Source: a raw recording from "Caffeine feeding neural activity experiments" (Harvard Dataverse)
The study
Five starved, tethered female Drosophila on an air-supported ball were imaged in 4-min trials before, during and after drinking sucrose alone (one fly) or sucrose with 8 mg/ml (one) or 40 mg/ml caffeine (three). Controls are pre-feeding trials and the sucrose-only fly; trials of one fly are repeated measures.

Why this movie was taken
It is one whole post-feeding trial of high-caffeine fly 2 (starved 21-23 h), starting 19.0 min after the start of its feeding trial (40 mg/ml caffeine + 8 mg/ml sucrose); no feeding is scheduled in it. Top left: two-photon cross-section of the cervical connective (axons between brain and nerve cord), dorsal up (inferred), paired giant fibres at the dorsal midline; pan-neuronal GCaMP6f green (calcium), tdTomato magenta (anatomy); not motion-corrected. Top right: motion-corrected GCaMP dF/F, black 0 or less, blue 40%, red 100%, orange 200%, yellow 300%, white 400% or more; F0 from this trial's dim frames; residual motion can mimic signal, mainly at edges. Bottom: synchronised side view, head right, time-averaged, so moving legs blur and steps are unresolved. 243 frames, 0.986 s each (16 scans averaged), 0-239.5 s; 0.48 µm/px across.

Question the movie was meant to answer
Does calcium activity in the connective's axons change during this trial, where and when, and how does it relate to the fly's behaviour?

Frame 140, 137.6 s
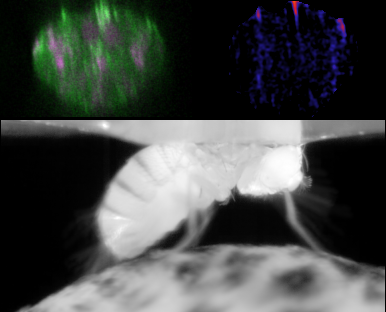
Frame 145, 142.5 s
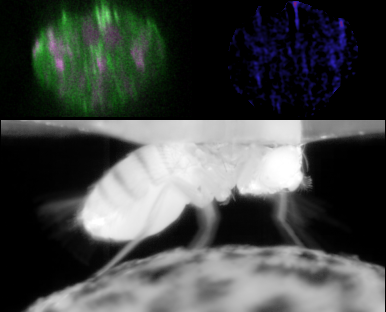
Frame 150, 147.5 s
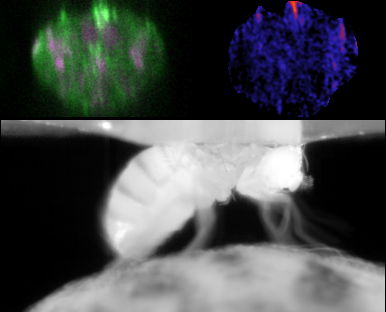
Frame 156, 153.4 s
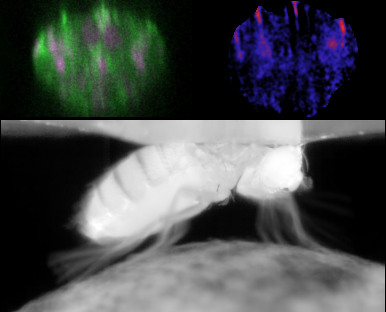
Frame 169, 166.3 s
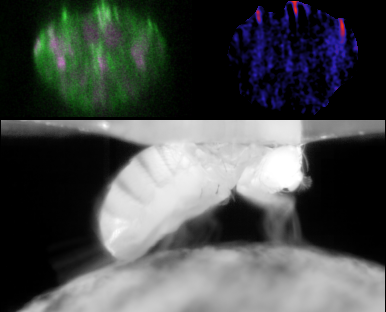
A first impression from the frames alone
The fly switches to a new hind-leg posture shortly before the lateral flares begin. Seen: in sampled frames to about 130 s the hind legs lie mostly beneath the abdomen. From 137.6-142.5 s limbs repeatedly fan out behind the abdomen (142.5, 153.4, 163.3, 166.3, 170.2, 184.1, 211.8, 218.7 and 225.6 s), a femur often lies raised along its flank, and a dark gap at the hind-leg base stays more open than before. The posture recurs with the ball slow or fast. Inference: this may be a lasting change in behavioural state, such as pushing, kicking, searching after lost foothold, or altered motor output. The first lateral flare comes about 10-15 s later, so the two may share a cause. The notes treat the sweeps as separate events, not as one transition.

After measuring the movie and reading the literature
Hind legs drift backward, without a clean switch
In one 4-minute trial of one caffeine-fed fly, the near hind thigh lay back along the abdomen in 3 of 35 sampled frames early on and 22 of 26 later, a gradual change with backward leg sweeps that a sugar-only fly also makes, so no link to caffeine or to nerve-cord flares is shown.

Two tests that the strong claim needs are missing: scoring of femur posture in the other movies, and full-rate pose tracking. Everything below about the femur rests on one trial of one fly.

What is seen. In masked, shuffled crops the near hind femur lay back along the abdomen in 3 of 35 frames before frame 140 and 22 of 26 after. Limb blur behind the abdomen passed a fixed score in 4 of 136 earlier frames and 41 of 104 later ones, although that score misses faint sweeps such as frame 33. Head and thorax are steady. Averaging to one frame per second could blur early femora away, but the ball is about as blurred during much of the late period as early on, so averaging alone is unlikely to produce the change.

What is not seen. There is no clean switch. A ramp from about 92 s fits the femur better than any step; the femur is already back at frames 86, 95, 126, 135 and 137; sweeps occur at frames 33, 49-50, 58, 97 and 131. The dark gap appears early too and is weak evidence. The abdomen also shifts backward, mostly before frame 120.

Relation to calcium. The lateral signal creeps up from about 77 s, before discrete flares from about 153 s. Two slow trends in one trial correlate whatever the cause. Late in the trial lateral signal does not follow femur posture (r=0.03) and follows sweeps weakly (r=0.19, p=0.20). Nine of eleven flares fall on sweep frames, better than any of 88 circular shifts, but with one frame of tolerance p is 0.14. The strongest sweep burst, frames 141-145, has almost no lateral signal.

Specificity. Sweeps appear in 4 of 5 other movies. Both sucrose-only trials have more in their second half (5 then 13; 6 then 46), while high-caffeine fly 3 has fewer (12 then 4). In the sucrose maps much of the lateral connective is dimmer during sweeps. The sucrose fly also shows a briefly reclined femur.

Explanation. I favour a graded postural shift with rearward leg actions that tethered flies make anyway (about 60%); which action is inferred, not resolved. A progressive caffeine effect stays open at about 20%: the paper reports a rigid pose with waves more than 29 min after high caffeine, but this trial cannot show a precursor. Passive loss of the ball is not excluded (about 15%).

Literature. Passages read in PMC9411199 do not describe the change. Treadmill pushing, backward walking and hindleg rubbing are established categories (PMC10076225). What is new is a description of one fly.

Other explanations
1. Progressive high-caffeine motor effect, preceding the reported waves and rigid pose: about 20%. For: 40 mg/ml; persistence of the reclined femur; paper reports a rigid pose with waves more than 29 min after feeding and no recovery. Against: 1 trial of 1 fly; fly 3 at the same time has fewer sweeps in its second half (12 then 4); both sucrose trials have more (5 then 13; 6 then 46); this fly is moving, not rigid. Needed and not run: femur scoring in the other movies; this fly's pre-feeding and later trials (not among the movies offered); 80-fps pose tracking.
2. Leg losing the ball or dragged back as the abdomen is repositioned: about 15% as sole cause. For: a limb hangs in air behind the abdomen in frames 144-145; abdomen edge moves back from x about 103 to 87 px, mostly before frame 120. Against: in frames 188, 213, 223, 228 a leg under the reclined femur appears to reach the ball, though which leg is uncertain. This is not excluded, and it was one of the first reader's own refuting conditions.
3. Averaging, camera shift or splice: under 5% for the change as a whole.
4. Posture and flares share a fast common drive: weak (tested, not a share of the above). For: 9 of 11 flares fall on sweep frames (base rate 0.38; no circular shift of 88 did as well); late sweep frames have lateral signal 0.135 vs 0.094; zero-lag correlation 0.36 with log sweep score peaks at lag 0. Against: with 1-frame tolerance p=0.14, with 2-frame p=0.18; frames 141-145; rank correlation p=0.20; opposite sign in the sucrose maps. Whole-movie correlations (0.53 sweeps, 0.61 femur) reflect a common trend.

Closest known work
Nearest opened: PMC9411199 (opened in part), the same experiment: late waves with a rigid pose; what is left as new is only a description of this one fly's hind-leg drift before that window. PMC10076225 (opened, passages): ball-tethered flies classified for treadmill pushing, backward walking, hindleg rubbing and abdominal grooming, with ascending neurons encoding behavioural state; says hindleg rubbing and abdominal grooming are hard to separate; the passages read have no caffeine and no slow posture shift. PMC6197219 (opened, passages): moonwalker neurons imaged in the connective around backward walking; not pan-neuronal in that test, no caffeine. PMC7710706 (abstract only): circuits for backward walking. One search on high-dose caffeine and leg behaviour in flies returned nothing close; that is not proof of absence.

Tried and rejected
Dark gap: the first automatic score picked up the notch between leg bases, and the enclosed-hole version did not discriminate; eye scoring used instead. Rank change-point for sweeps (94 s) is probably driven by small abdomen-edge blur, hence the 2,500 threshold, which in turn misses faint sweeps. Whole-movie correlations of posture and lateral signal rejected as coupling evidence (common trend). dF/F was decoded from displayed colours with compression errors, so lateral values are relative. Not run: femur scoring in other movies, ball direction, pose tracking.

